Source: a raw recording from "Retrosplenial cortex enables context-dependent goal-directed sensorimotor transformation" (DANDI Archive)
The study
Thirsty head-fixed mice learn to lick for water within 1 s of a 3 ms deflection of one whisker, but only while one of two background noises plays (alternating every 20 trials); licking after a 10 ms tone is always rewarded. The authors ask how context changes cortical activity from sensation to movement.

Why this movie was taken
It is one excerpt from a collection of imaging sessions in calcium-indicator mice and calcium-insensitive controls, not chosen for its content. Left dorsal cortex, awake, widefield through the cleared skull; single cells not resolved. GCaMP6f in layer 2/3 excitatory neurons (line inferred): brighter means more population calcium, but blood volume also alters brightness. One dF/F panel, each pixel's 25th percentile subtracted, black -2.6% to white +6.1%; no haemodynamic, motion or bleaching correction. Anterior right, lateral up, midline at bottom; top right is outside the brain and can flicker. Pixels 27.8 µm, enlarged 2x. 200 frames, 0.15 s each (15 raw frames averaged), 0-29.85 s. Brown noise (whisker unrewarded): whisker 2.9 s (lick ~3.2 s) and 11.0 s (lick ~11.3 s), no water; tone 29.1 s (lick ~29.7 s), water. Other movements are not listed. Approximate positions (x from left, y from top, %): whisker S1 (36,42), S2 (34,26), auditory (26,18), tongue/jaw S1 (61,41), tongue/jaw M1 (74,52), anterolateral motor (80,66), whisker M1/M2 (70,81), retrosplenial (43,90).

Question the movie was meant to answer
Does cortical fluorescence change around the whisker, tone and lick events, and if so where, when and for how long?

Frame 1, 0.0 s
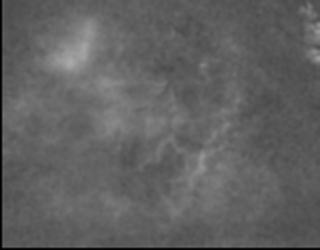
The excitatory neurons of layer 2/3 across this mouse's left dorsal cortex carry GCaMP6f, so each area reports the pooled calcium that follows its cells' firing. From other work, a whisker deflection activates whisker S1 first, then S2, whisker motor cortex and finally anterolateral motor cortex, while licking engages the tongue and jaw areas [PMC8285666]. Brown noise tells this mouse that the whisker is unrewarded, yet it will lick after both deflections, so the recording can follow cortex from touch to movement, and later from rewarded tone to lick.

Nearly three seconds before the first deflection, the cortex is awake but fairly quiet. Auditory cortex is the exception: an elongated, bent patch at its expected position stands roughly 3% above baseline, while whisker S1, S2 and the motor areas show only diffuse elevation of about 1-1.5%. The continuing noise could contribute to this patch, but so could spontaneous activity, and one frame cannot separate them. Branching pial vessels stand out slightly brighter than the surrounding tissue between the somatosensory and motor fields. Neurons do not form such lines; less absorbing blood than at baseline, or slight brain movement, could, so the blood signal is already mixed with the calcium signal.

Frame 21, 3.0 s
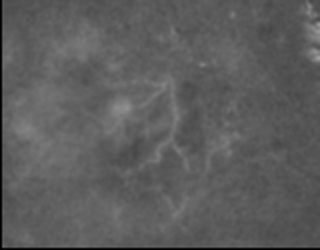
Whisker S1 is answering the deflection. About 0.1 s after the touch, a compact spot at its expected position stands near 2% above baseline and about 1% above the surrounding cortex, and it was absent up to 2.9 s. Thalamic input probably drove the layer 2/3 cells of this whisker's column and its neighbours to fire together. In a related licking task, such a fast whisker response appeared only in mice with a calcium sensor, not with a calcium-blind protein [PMC8285666], so calcium is the likelier source.

The response is not confined to whisker S1. S2, auditory and posterior cortex each rise by a further 1.1-1.3% in the same step, without a clear focus of their own, while tongue/jaw and whisker motor cortex gain about 0.5% and anterolateral motor cortex almost nothing. Lateral spread of the touch response, arousal or the coming lick, about 0.2 s away, could cause this; no displacement of the brain is evident yet.

Before the touch, activity waxed and waned without any listed event. The auditory patch was gone by 1.1 s, returned weakly at 2.0 s and faded again. The noise played throughout, so a steady response to it does not explain the patch; spontaneous activity fits better.

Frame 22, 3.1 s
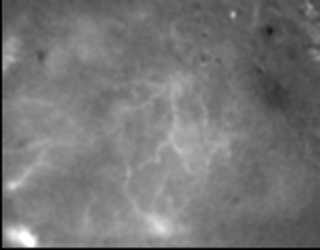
The mouse is starting its lick (about 3.2 s), and the local touch response has given way to a change across most of dorsal cortex. Within one 0.15 s step, most fields rise by roughly 1-1.5% and limb/trunk and midline cortex by about 2%, so the whisker S1 spot barely stands out. A diffuse patch between the expected tongue/jaw S1 and M1 brightens too, and a weaker rise reaches toward whisker motor cortex, but anterolateral motor cortex shows no distinct focus.

Much of this step is probably not calcium. The most intense signals follow vessels and the midline, probably large veins shifting, while small bright and dark spots appear laterally and an anterolateral strip darkens. In a calcium-insensitive mouse of the same study, medial cortex jumps by about 2%, and tongue/jaw S1 by about 1%, in one step just before its lick, with the same bright midline veins. Cells here may well fire with the preparation and execution of licking, as in other licking tasks, but a diffuse rise of this size and speed can come from brain movement and blood alone, so its neuronal share is unknown.

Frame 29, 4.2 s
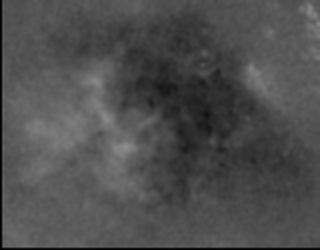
After the unrewarded lick, the cortex dims first in front while posterior fields stay bright longer. The rise in and medial to tongue/jaw S1 is strongest around 3.3-3.5 s, with a second tongue/jaw peak near 3.8 s. Cortex medial and posterior to whisker S1, probably limb/trunk and parietal areas, together with a more posterior field, probably visual, is brightest at 3.8-3.9 s, about 3% above baseline. Continued body or face movement, or arousal, could sustain this activity; neither is recorded here.

Between 3.9 and 4.2 s, a broad region including tongue/jaw S1 and M1 and reaching anterolateral motor cortex falls, in places to about 1.5% below baseline. GCaMP6f decay can explain a return toward baseline but hardly such a deep trough. Blood arriving within about 1 s of the lick-related activity probably absorbs light and masks calcium, consistent with the bright vessels fading; reduced firing may contribute. The midline and lateral movement signals largely disappear by 3.6 s, which favours calcium for the later posterior peak. It does not prove it, because posterior cortex also stays bright, near 2%, while central cortex fades in a calcium-insensitive mouse of this study.

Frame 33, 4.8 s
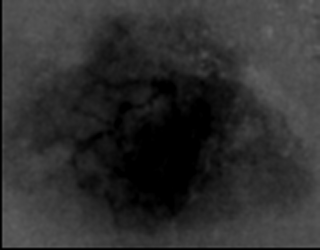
Blood is now flooding the cortex that was active around the lick, and it overrides the calcium signal. The tissue in and around tongue/jaw S1, already below baseline at 4.2 s, keeps darkening, while the branching pial vessels between it and whisker S1 swing from brighter than their surroundings to darker by 4.2-4.3 s and stand out sharply by 4.3-4.5 s. Vessels and tissue thus fall almost together, the vessels more steeply, until a core medial and posterior to tongue/jaw S1, probably limb and trunk cortex, lies at or below the -2.6% display floor, its true depth hidden. This fits functional hyperaemia: active neurons and astrocytes signal arteries to dilate, the capillary bed fills, and haemoglobin absorbs more light. Calcium-insensitive mice of this study darken in the same central region within 1-3 s of licking, which supports the reading of the trough as blood.

The posterior activity fades too, with a last patch posteromedial to whisker S1 surviving to 4.5 s; calcium decay and masking probably both contribute. The outermost posterior and midline margins change far less, arguing against a uniform dimming of the light. Reduced firing cannot be judged beneath this absorption.

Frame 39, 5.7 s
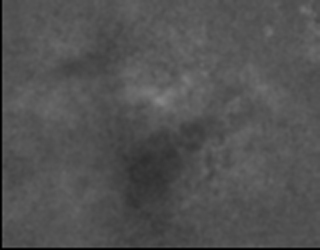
Blood is draining from the lick-activated cortex, so the calcium signal is becoming readable again. Most of the recovery falls between 5.0 and 5.3 s: the dark pial branches thin and vanish by 5.6 s, and lateral and motor fields return close to baseline. Arteries probably constrict back and haemoglobin absorption falls, perhaps helped by renewed firing. A field posterior to whisker S1 lags until about 5.6 s, in keeping with its later activity, while limb/trunk cortex remains about 1% below baseline.

Meanwhile auditory cortex activates: a compact patch appears at 5.0 s, peaks at about 2% near 5.3-5.4 s and is gone by 5.7 s. No tone is listed, and the noise is continuous, so this again looks like spontaneous or unlisted-behaviour activity. As that fades, small foci appear near tongue/jaw S1, then between it and whisker S1 at 5.7 s. They are probably local neuronal activity, but clearing blood there could exaggerate them.

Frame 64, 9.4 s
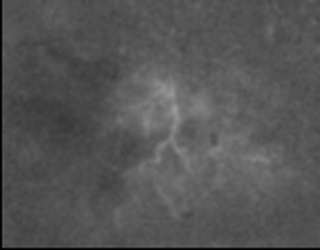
Without any listed stimulus or lick, the cortex produces two further episodes as large as the touch response. By 6.3 s the limb/trunk core has cleared, and at 6.5-6.9 s a focus medial to tongue/jaw S1 reaches nearly 3%, with separate patches in auditory, posterior and lateral frontal cortex. After a lull at 7.2-7.5 s, when somatosensory cortex dips slightly, activity rises broadly by 8.2 s. It is strongest in posterior, probably visual, cortex and in face cortex, at about 2.5-3%. By 8.9 s it is concentrated between whisker and tongue/jaw S1 and across tongue/jaw M1, and by 9.4 s both are weakening. The midline displacement seen at the lick is absent throughout, so calcium is the likelier source. Arousal or small unlisted movements could drive it; the frames suggest a posterior-to-anterior shift but cannot show travelling activity.

Meanwhile the forked pial vessel that had darkened turns bright again by 6.3 s and stays so, even through the lull. It was nearly as bright before the first touch, so it has mostly returned to its resting state rather than clearly overshooting. Posterior cortex falls just below baseline by 9.4 s, about 1.2 s after its peak, a lag resembling the earlier blood response, though reduced firing could add to it.

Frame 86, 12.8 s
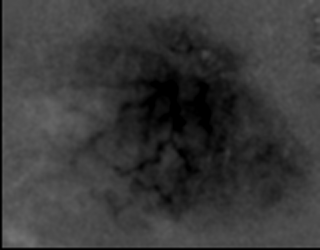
The mouse repeats the sequence seen at the first unrewarded lick, touch, movement and then a blood surge, but this time from a busier cortex. A focus posterior to whisker S1 lights up by 10.1 s and passes 3%, and by 10.5 s posterior, probably visual, cortex and much of somatosensory cortex are active without a listed event. This background is fading when the touch lights a small patch in whisker S1 at 11.1 s. It rises about 0.7% over its surroundings at the same site and delay as the first response, a local step second only to that one, so a second touch response is likely.

At lick onset, 11.3 s, limb/trunk and midline cortex jump by about 2% with bright midline veins and anterolateral spots, much as at the first lick, so brain movement again contributes. By 11.8 s a focus just lateral to tongue/jaw S1 and a more medial field, probably limb/trunk cortex, stand at 3-3.5%, and the medial field lasts to 12.2 s, perhaps from body movement.

By 12.8 s branching vessels and tissue around tongue/jaw S1 reach the display floor, and darkening extends into motor cortex. Coming 1.5 s after the lick, this supports functional hyperaemia. It masks calcium even in limb/trunk cortex, while posterior cortex stays slightly elevated.

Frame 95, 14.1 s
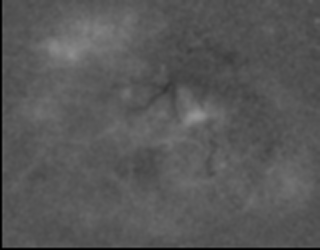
The hyperaemia crests and then drains quickly, unmasking local activity. At 12.9-13.2 s, somatosensory and limb/trunk cortex sits at the display floor, with milder absorption extending into whisker S1 and motor cortex. Most recovery comes between 13.2 and 13.7 s, about 2-2.5 s after the lick and as fast as the first time, probably as arteries constrict and blood volume falls. A patch medial to tongue/jaw S1 clears later, and a forked vessel remains faintly dark at 14.1 s.

Auditory cortex shows a weak patch from 13.2 s that grows to roughly 2% by 14.1 s, while posterior, probably visual, cortex brightens around 13.5-13.7 s and fades. A compact focus in tongue/jaw S1 is absent at 13.8 s and about 2.5% above baseline at 14.1 s. Clearing blood may help, but a spot rising above its surroundings fits local firing, perhaps from an unlisted mouth movement. Auditory and orofacial foci also followed the first surge, so behaviour after licking may drive them, though two repeats cannot exclude spontaneous activity.

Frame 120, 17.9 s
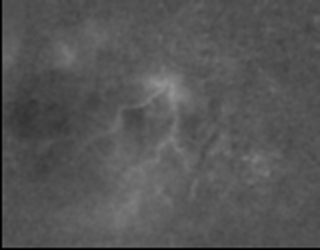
With no listed stimulus or lick, cortex passes activity among separate fields, again resembling spontaneous or movement-related activity. The orofacial focus is gone by 14.7 s, while auditory cortex stays active, tightens into a spot near 2.5% at 15.3 s, wanes, then flares once more at 17.2 s under unchanged noise. Posterior, probably visual, cortex and somatosensory cortex between whisker and tongue/jaw S1 brighten by 15.9 s. At 16.2 s activity peaks at about 2.3% just anterior to tongue/jaw S1, and by 17.1 s face cortex, between whisker and tongue/jaw S1, flares again to about 2.6%. The posterior field fades first. A weaker patch appears at the expected anterolateral motor position by 16.6 s, breaking into small spots by 17.9 s; unlisted mouth movement could drive it, though brain displacement may add to the spots.

The forked vessel turns from dark to bright by 15.9 s, but only to about its contrast before the first touch, so its blood volume has probably returned to rest. Posterior cortex dips about 0.7-1% below baseline by 17.2-17.9 s, repeating the delayed trough seen at 9.4 s, which fits local hyperaemia, perhaps with reduced firing. The medial dimming at 14.7 s is harder to assign, because nearby vessels were already clearing.

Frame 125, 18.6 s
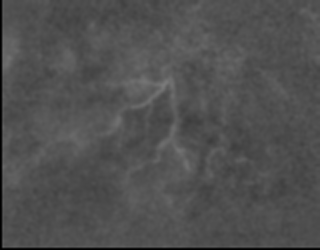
Auditory cortex fires in a brief, synchronous burst, although no tone is listed. Between 17.9 and 18.0 s, two joined foci there rise within one step to roughly 3% above baseline, then fade over about 0.4-0.5 s. Such a fast rise and slower decay fit GCaMP6f calcium after a short volley, not blood. The foci may be separate auditory fields, and their bent outline recalls the opening patch. An unlisted sound, perhaps self-made, or spontaneous activity could trigger them.

A second focus, in somatosensory cortex between whisker and tongue/jaw S1, was already active at 17.9 s. It strengthens through 18.0-18.1 s and fades by 18.5 s, so the two fields overlap without a shared onset. The forked vessel stays bright after this focus has gone, separating the slower vascular signal from calcium. Posterior cortex recovers from its trough by 18.3-18.6 s, as expected if blood is draining, while the weak medial activity near retrosplenial cortex and the anterolateral spots subside.

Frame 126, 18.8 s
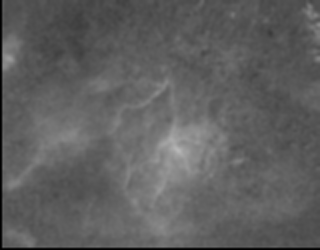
The mouse probably moves, and limb/trunk cortex brightens abruptly, with no listed touch, tone or lick. Within one 0.15 s step, a field medial to tongue/jaw S1 and reaching toward tongue/jaw M1 rises from near baseline to roughly 2%. Posterior, probably visual, cortex brightens more weakly at the same step, and a faint rise appears anterior to retrosplenial cortex, while auditory cortex and whisker S1 show no distinct focus. A body movement or an unlisted lick would explain this pattern, through limb sensation, motor output and arousal, but the frames cannot show which came first.

Brain displacement supports a movement, yet also contaminates the signal. New line-like vessel segments appear medially and posteriorly, the midline corner brightens, and spots emerge at the anterolateral edge, closely resembling the step at both listed licks. In a calcium-insensitive mouse of this study, medial cortex rises by about 2% in one step at such moments, so neither the speed nor the size here shows that calcium rose. The brightest point, about 3%, lies on a vessel fork; the diffuse patch around it is more compact than in that control, which leaves local firing plausible.

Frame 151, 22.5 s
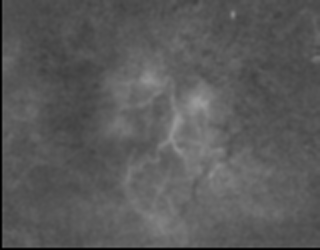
Medial cortex shows the brightening-then-blood sequence again, this time with no listed touch, tone or lick; an unlisted lick cannot be excluded, because the brain shifts as it did at both listed licks. A focus posteromedial to whisker S1 joins at 18.9 s, at about 2.6%, limb/trunk cortex peaks near 2.8% at 19.2 s, and cortex lateral to tongue/jaw S1 brightens alongside. By 20.0 s, about 1.2 s after onset, tissue around tongue/jaw S1 falls roughly 1% below baseline. This timing fits hyperaemia, milder than after the licks, though reduced firing may add to it.

Auditory cortex behaves independently: it lies up to 0.6% below baseline during the episode, then two foci flare to about 1.5% or more at 19.5-19.8 s, too focal to be displacement, and fade. Posterior, probably visual, cortex stays weakly active to 20.7 s. The forked vessel turns bright from about 21 s, back to its resting contrast. By 22.5 s two foci near 2-2.5% appear, one in tongue/jaw S1 and one anterolateral to whisker S1, probably face cortex. Their compactness favours local firing. Similar foci also appeared at 8-9 and 16-18 s, so a link to the preceding blood surge is weak.

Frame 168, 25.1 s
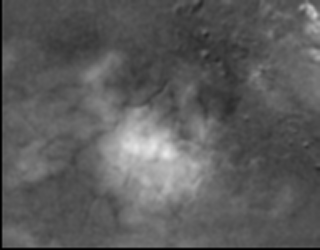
Limb/trunk cortex launches the strongest activity so far, without a listed touch, tone or lick. It follows a relative lull: the face focus dims from 22.9 s, while the tongue/jaw S1 focus waxes and wanes but is still present at 23.7 s. The rise starts at 23.9 s, with the midline signs of brain displacement, and by 24.1 s much of dorsal cortex has risen. By 24.6 s activity is concentrated medial to whisker S1; the core peaks near 6% at 24.9 s, farther anterior, and is near 5% at 25.1 s. Elongated activity near S2 and a weaker posterior, probably visual, field accompany it. Limb feedback, motor output and arousal during a body movement could explain this, and displacement persists to 25.1 s, suggesting the movement continues. Displacement and blood can brighten medial cortex without calcium, as in a control of this study, but the compact core moving over about 1 s favours renewed firing as well.

Blood is probably arriving at the lateral and anterior edges: the forked vessel's lateral branch turns from bright to dark, and tongue/jaw S1 falls back to baseline, with cortex beside it almost 1% below. That delay of 1.0-1.3 s matches earlier surges, though displacement contributes.

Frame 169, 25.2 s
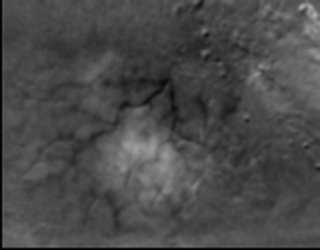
Blood is now surging through the pial network and cutting into the limb/trunk signal. In one 0.15 s step, about 1.3 s after activity began to rise, the forked vessel between whisker S1 and tongue/jaw S1 turns sharply dark along both arms, and finer branches darken posteriorly and toward retrosplenial cortex. Tongue/jaw S1 falls about 1% in the same step, and the limb/trunk core drops from about 5% to 2.5% but stays the most active field, while the elongated activity near S2 weakens. The vessel had been losing its brightness for about 0.5 s while the core stayed bright, so here the vessels lead, which fits arterial dilation ahead of capillary filling. The core's calcium would hide an early tissue response, and at the first surge vessels and tissue darkened almost together.

The core roughly halves, which is fast for GCaMP6f decay alone, so falling calcium, added absorption and displacement probably combine. The branches extend well beyond the active core, perhaps because dilation spreads back along arteries, as in other work [PMC7481125], or because arousal alters blood flow more widely. Paired bright and dark spots anterolaterally show that displacement persists, but most of the forked vessel darkens without a matching bright edge, favouring absorption there.

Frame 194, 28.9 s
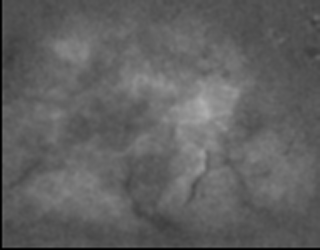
Limb/trunk cortex flickers on, then blood and brain displacement subside, so the cortex is more readable just before the tone. The core recovers to almost 4% at 25.8 s, drops to about 2% one step later and revives to about 3% at 26.3 s, even as the forked vessel stays dark. Absorption therefore cannot alone set the core's level, and renewed firing with continued body movement fits, though such jumps also carry displacement. At 26.4 s posterior, probably visual, and auditory fields brighten to about 2% and 1%.

The forked vessel stands darkest against its surroundings at about 26.4 s. Paired bright and dark edges across the cortex show strong displacement from 26.1 s, peaking at 27.0 s and gone by 27.8 s, as if the movement had ended. The vessel clears more slowly, still dark at 27.9 s and faint by 28.5 s. Midline cortex stays about 1-1.5% low to 28.2 s and limb/trunk cortex is about 1% below baseline at 28.4 s, probably from residual blood.

Tongue/jaw S1 rises from 28.1 s to about 2.5% by 28.9 s, as the nearby vessels clear. Weaker auditory and posterior patches precede the tone by about 0.2 s, so neither is evoked by it.

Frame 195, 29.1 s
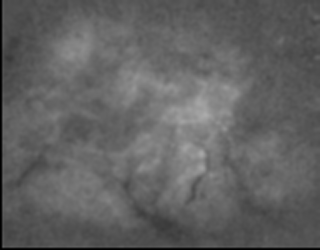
Cortex changes little as the tone sounds, and auditory cortex gives no clear tone response yet. This step covers only the first 0.15 s after the tone. The field medial to whisker S1 and posteromedial to tongue/jaw S1 gains just 0.4%, with a small elongated focus inside it that gains about 1.4%, and whisker S1 gains less than 1%. The focus may be local firing in limb/trunk cortex, but similar small steps occur at other times without a listed event, and residual blood drainage could add to it. Face and tongue/jaw cortex stay at about 2-2.5%, already raised before the tone.

No displacement of the brain is evident, so any movement has hardly begun. The auditory patch was already active and gains only 0.3%, no more than its earlier spontaneous changes. From other work, cortex answers sound within tens of milliseconds, but a response could be hidden in that activity or barely sampled here. Anterolateral motor cortex shows no distinct rise, with the lick still about 0.6 s away.

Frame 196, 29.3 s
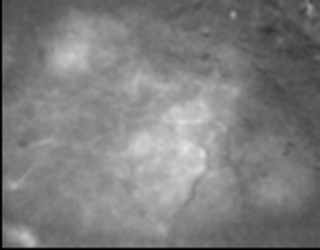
Auditory cortex may now be answering the tone, about 0.15-0.2 s after it sounded. In one 0.15 s step its patch rises by roughly 1.7% to near 4%, well above its slight change at 29.1 s. But cortex around it rises by 1.2% too, so only about 0.6% is local, no more than some of its earlier changes without a tone. The focus itself is likely calcium, since calcium-insensitive mice of this study show none there after a tone; whether the tone evoked it remains open.

Much of dorsal cortex rises together. Limb/trunk cortex reaches roughly 3-3.5%, including a focus medial to whisker S1, and tongue/jaw S1 strengthens. A frontal patch medial to the expected anterolateral motor position also grows to about 2%. With the first listed lick still about 0.4 s away, this could reflect lick preparation, arousal or an early movement.

Brain displacement begins in this same step and favours movement: a posterior vessel flips from dark to bright, while midline and anterolateral spots appear, nearly as at the earlier licks. In one calcium-insensitive mouse, a tone before a lick is followed within 0.3 s by medial brightening of about 3%, so the diffuse rise cannot be credited to calcium alone.

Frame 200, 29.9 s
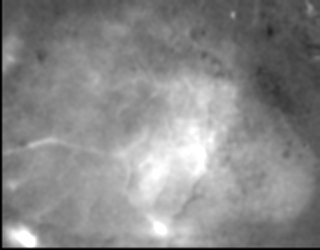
Limb/trunk cortex brightens more than at any other time in the movie, before the first listed lick, so water cannot have triggered it. By 29.4 s, about 0.3 s after the tone, a core medial to tongue/jaw S1 passes the +6.1% display ceiling, hiding its true peak. It spreads posteromedially and is largest at 29.6 s. It shrinks by 29.7 s, as licking begins, and breaks into separate foci near 5-6% by 29.9 s. Its compact core and size favour a calcium component, driven by a tone-triggered movement or arousal. Yet a calcium-insensitive mouse of this study, already bright medially, gains about 3% there after its tone and also nears its display ceiling before licking, and brain displacement is strong here, so the neuronal share is unknown.

Auditory cortex loses most of its focus in one step by 29.4 s, faster than the 18.0 s burst faded; displacement may contribute, so the tone response remains tentative. Tongue/jaw S1 stays near 3.5-4%, and a broad frontal field, including anterolateral motor cortex, holds about 2-2.5%, fitting preparation and licking, although movement alone lifts both fields in that control. The movie ends too soon after the lick to show reward or blood responses.

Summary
Layer 2/3 excitatory cells in separate cortical fields probably fire with touch and spontaneously, while movement lifts the signal widely through calcium, brain displacement and blood together. At 3.0 s whisker S1 produced a compact spot of about 2%, 1% above its surroundings, with a 1% rise in S2, auditory and posterior cortex; at 3.1 s, near lick onset, brightening became widespread with strong displacement, and posterior fields stayed bright until about 3.9-4.5 s. Blood probably darkened tissue and pial vessels from 4.2 s, clearing mostly by 5.3 s. The second touch again lit whisker S1 at 11.1 s, and its lick ended in a similar surge, drained by about 13.7 s.

Comparable changes arose without listed events: focal auditory activity, notably at 18.0 s, broad episodes at 6.5 and 8.2 s, and limb/trunk episodes at 18.8 and 23.9-26.3 s, the last two each followed by darkening. Movement is likely in both limb/trunk episodes, since the brain shifted as at the licks. After the tone (29.1 s), auditory cortex reached about 4% at 29.3 s, while limb/trunk cortex passed the display ceiling by 29.4 s and was breaking into foci by 29.9 s, after lick onset.

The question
Partly. Fluorescence changes around every event, but cause is clear for few. Whisker S1 is the firmest: its two largest local steps in the movie follow the two touches (about 0.95% at 3.0 s and 0.7% at 11.1 s), lasting one or two steps, and two calcium-insensitive mice lack them. Lick-related brightening covers somatosensory, medial and motor cortex at 3.1-3.9 s and 11.3-12.2 s, followed by probable blood absorption at 4.2-5.3 and 12.3-13.7 s. One calcium-insensitive mouse shows diffuse rises of about 2-3% around its licks, and both such mice darken afterwards, so these parts cannot be credited to neurons without correction. Similar positive midline and frontal signals in calcium-blind mice are known from a related task [PMC8285666]. The tone precedes an auditory rise at 29.3 s, mostly gone by 29.4 s, only 0.6% of it local, and a limb/trunk burst through 29.9 s that a control partly reproduces. With one noise context, three trials and no later frames, the movie cannot test context or reward.

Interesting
1. Movement-like episodes without a listed event (18.8 and 23.9 s) displaced the brain much as the listed licks did. They could be unlisted licks or body movements, with limb/trunk firing hidden in a mixed signal. Confidence is fairly high for movement, low for its type and for the neuronal share. Face and body video, lick-sensor traces and a calcium-independent reference wavelength would separate these.

2. The forked vessel darkened almost together with the tissue at 4.2-4.7 s but ahead of it at 24.6-25.2 s, where calcium may have hidden the tissue response. Between surges it was bright to a similar degree as before the first one, so an after-surge undershoot is not needed. Confidence is moderate for a vascular origin, low for vessel type. Two-wavelength reflectance imaging and two-photon measurement of vessel diameter would test it.

3. Auditory cortex activated repeatedly without a listed tone (0.0, 5.3, 14.1-17.2, 18.0 and 19.7 s) under continuous noise, at 19.7 s just after lying below baseline. Spontaneous volleys or self-made sounds are possible. Confidence is fairly high that the 18.0 s burst was calcium, because it was focal, fast and free of displacement, but low about its cause. Microphone recording, silent periods and local electrophysiology would help.

